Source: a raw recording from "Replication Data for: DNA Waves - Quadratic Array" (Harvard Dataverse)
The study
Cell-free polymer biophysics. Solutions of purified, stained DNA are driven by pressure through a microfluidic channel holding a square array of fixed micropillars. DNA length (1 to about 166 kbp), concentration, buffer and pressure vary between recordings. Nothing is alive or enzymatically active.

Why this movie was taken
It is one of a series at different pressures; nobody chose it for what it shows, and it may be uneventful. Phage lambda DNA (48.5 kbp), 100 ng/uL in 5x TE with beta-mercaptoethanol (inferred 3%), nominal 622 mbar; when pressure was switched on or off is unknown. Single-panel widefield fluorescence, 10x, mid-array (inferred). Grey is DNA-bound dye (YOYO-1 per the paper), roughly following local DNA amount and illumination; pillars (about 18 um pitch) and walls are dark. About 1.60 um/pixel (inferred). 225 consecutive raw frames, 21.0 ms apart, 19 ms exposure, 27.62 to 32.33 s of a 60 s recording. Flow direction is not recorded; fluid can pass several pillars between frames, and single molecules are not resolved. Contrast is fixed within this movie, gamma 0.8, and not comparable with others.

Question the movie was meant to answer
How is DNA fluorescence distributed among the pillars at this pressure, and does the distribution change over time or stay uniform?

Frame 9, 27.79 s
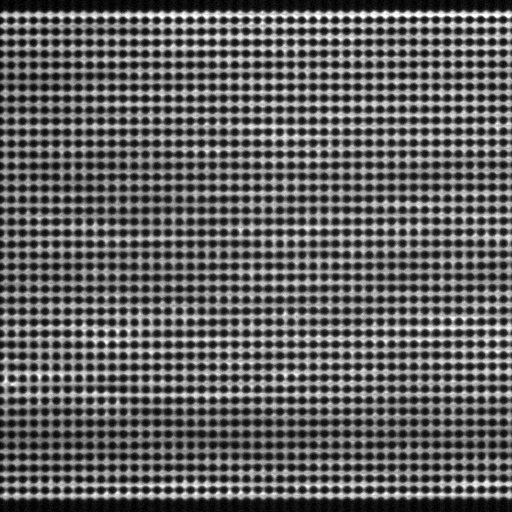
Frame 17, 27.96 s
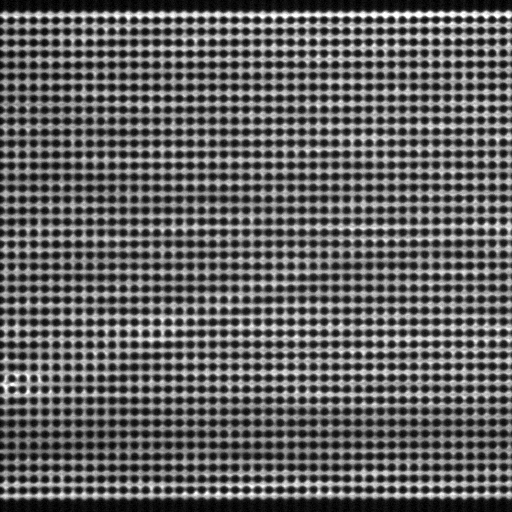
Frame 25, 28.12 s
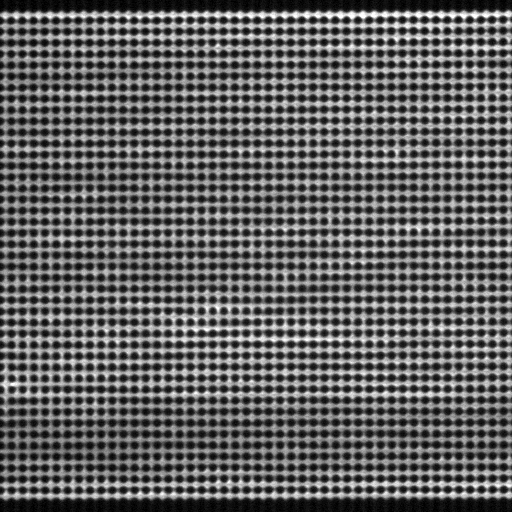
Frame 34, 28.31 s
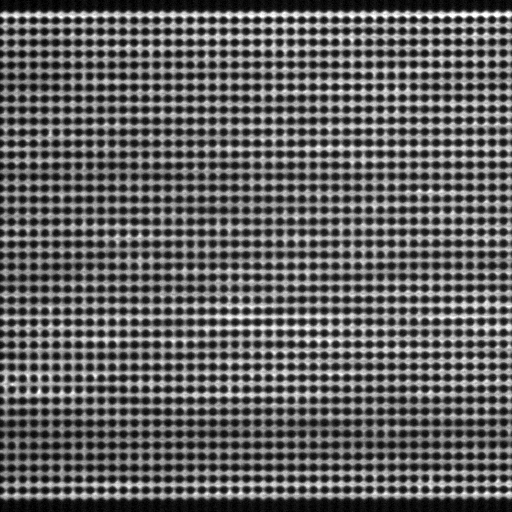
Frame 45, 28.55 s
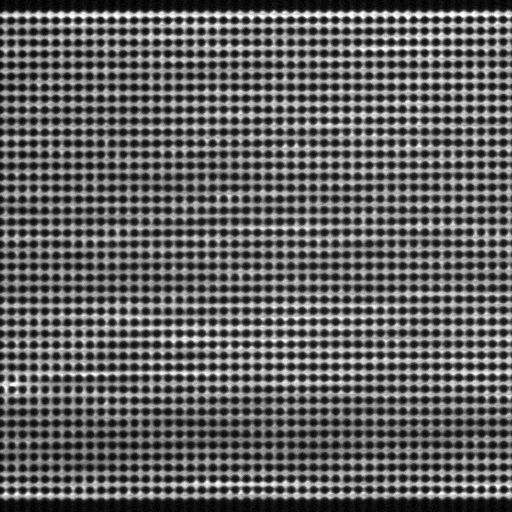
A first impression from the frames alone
One lodged site casts a V-shaped wake whose upper arm returns at nearly the same angle. Seen: bright patches on the upper arm lie roughly 18-22 pillars downstream and 6-8 rows above the site at about 28.12, 29.58, 31.38 and 31.70-31.78 s, an angle near 20 degrees. A lower arm appears at times, for example around 29.53, 30.9 and 31.63 s. The fluid crosses the field in about six frames, so a pattern returning to the same lanes is not a parcel. Inference: an obstruction diverts flow sideways. If the arm is instead a wedge set by a disturbance spreading sideways through stretched coils, this slope and about 6 mm/s would imply sideways spreading near 2 mm/s. The frames do not separate simple diversion from an elastic wave.

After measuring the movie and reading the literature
Lodged DNA speck trails a V-shaped flicker pattern
In one of five recordings, DNA brightness keeps flickering along two slanted lines that form a V downstream of a bright speck stuck between pillars; the lines stay put while fluid rushes through, and whether the speck causes them is untested.

One of five movies shows a clear V. At 622 mbar a bright body sits fixed between pillars at the left edge; that it is lodged DNA is inferred. Fluctuation maps show two ridges opening downstream from its lane: upper 21.6 degrees, lower 26.9 degrees, both stable between halves. The upper beats every null line; the lower does not. The fitted lines meet about five pillars past the body, within one row.

What is not tested comes first. No movie holds pressure fixed while adding or removing the body, the apex is partly out of view, and there is no Newtonian control. Two checks went against a causal body: its brightness does not lead the arm, and a body inside the field at 1500 mbar has no downstream V.

What is seen is firm. Fluid texture moves right at 64 px per frame or more, about 5-6 mm/s, while arm brightness lasts about ten frames and moves outward at 4-24 px per frame depending on method. In bright bouts the dead-zone slits between pillars gain 20-25 percent, open lanes about 5 percent. Inside the V, slit fluctuation is 0.167, against 0.194 and 0.199 outside, in both halves. Against 40 displaced wedges none was as calm on raw data, two after smoothing. At 422 mbar the same area is not calmer than its flanks.

The reading I favour, at about even odds, is that the body seeds or pins the known DNA-wave instability. Waves at 1500 mbar have the upper arm's tilt, and sister papers describe DNA filling the gaps as waves pass. The falling family at 1500 mbar is flatter than the lower arm, which counts against it. A sheltered wake whose border is unstable is the chief rival. Newtonian diversion is unlikely on general grounds; the displacement test on the arm itself was uninformative. The first reader's 2 mm/s sideways speed is only flow speed times slope. A Mach-like line predicts about 59 px per frame along the arm; only 3-8 percent of bootstrap peaks allow that, but the peaks are broad.

Could processing make it? The frames are consecutive and raw, without duplicates or averaging; widefield projection through a shallow channel cannot create slopes across lanes, and the same optics at other pressures show no V. The excerpt covers 4.7 s of 60 s, so permanence beyond that is unknown. The nearest opened paper, PMC10893274, has the waves but no V pinned behind a stuck body. The source paper itself could not be opened.

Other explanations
1. Border of a sheltered, calmer wake, with no wave seeding. About 25%. For: interior slit CV 14-16% below the flanks; at 422 mbar the same area is not calmer than its flanks (0.162 against 0.135 and 0.156). Against: two of 40 null wedges are as low after smoothing; a calm border alone does not explain why the upper arm exceeds the undisturbed level (0.231 against 0.186).
2. Oblique waves from upstream that happen to cross this lane. About 12%. For: site does not lead the arm; crossing 5 pillars downstream. Against: two opposite slopes meet within one row of the body and no other ridge like it is in the field.
3. Mach-like elastic line with 2 mm/s sideways speed. About 7%. That speed is flow speed times slope, not a measurement. Features should then run along the arm at about 59 px/frame; measured 4-24. In block bootstraps only 3-8% of peaks are as early as that predicts. But the peaks are broad and correlation at the flow lag is only slightly lower (e.g. 0.48 against 0.50), so it is disfavoured, not excluded.
4. Simple Newtonian diversion. About 5%. Established knowledge: steady, local, fore-aft symmetric. Texture beside the arms keeps its lane (dy=0), but the upper-arm and near-site boxes hit the search limit, so that test says nothing on the arm itself.
5. Imaging artefact: about 1%.

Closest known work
Nearest, opened: PMC10893274. Same: lambda DNA in a quadratic array, oblique waves in a narrow cone of angles, DNA growth and shedding in gaps. Differs: 400 ug/mL, waves fill the device with no local bias. What is left as new: a V held in place behind a stuck body, with a calmer interior.
PMC10603618 (opened): two mirrored wave orientations for circular pillars; DNA accumulates in vortices as a wave passes. Differs: triangular pillars, no stuck body.
PMC9611613 (opened): pulsing and waves in DNA sorting arrays; no V in passages read.
PMC6368571 (opened): elastic waves between two obstacles, Mach number up to about 0.3; no wedge in passages read.
PMC9852286, PMC9709659: search abstracts only.

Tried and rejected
- A check returned nothing; rerun in checks. Without temporal high-pass the static pattern gave zero shift; the high-passed measure also recovers flow at 422 mbar.
- Site as trigger: no lead.
- Texture diversion on the arm: uninformative, search limit.
- Slit CV maps spoiled by NaNs; remade in a check.
- Wedge test failed on a threshold; rerun in checks. Dim-light noise does not explain a calm interior: its slit brightness (0.282) lies between above (0.302) and below (0.248).
- Earlier creep estimate of 4-12 px/frame widened to 4-24 after checks.
- Flow speed at 1500 mbar not measurable, so angle against speed is untested.

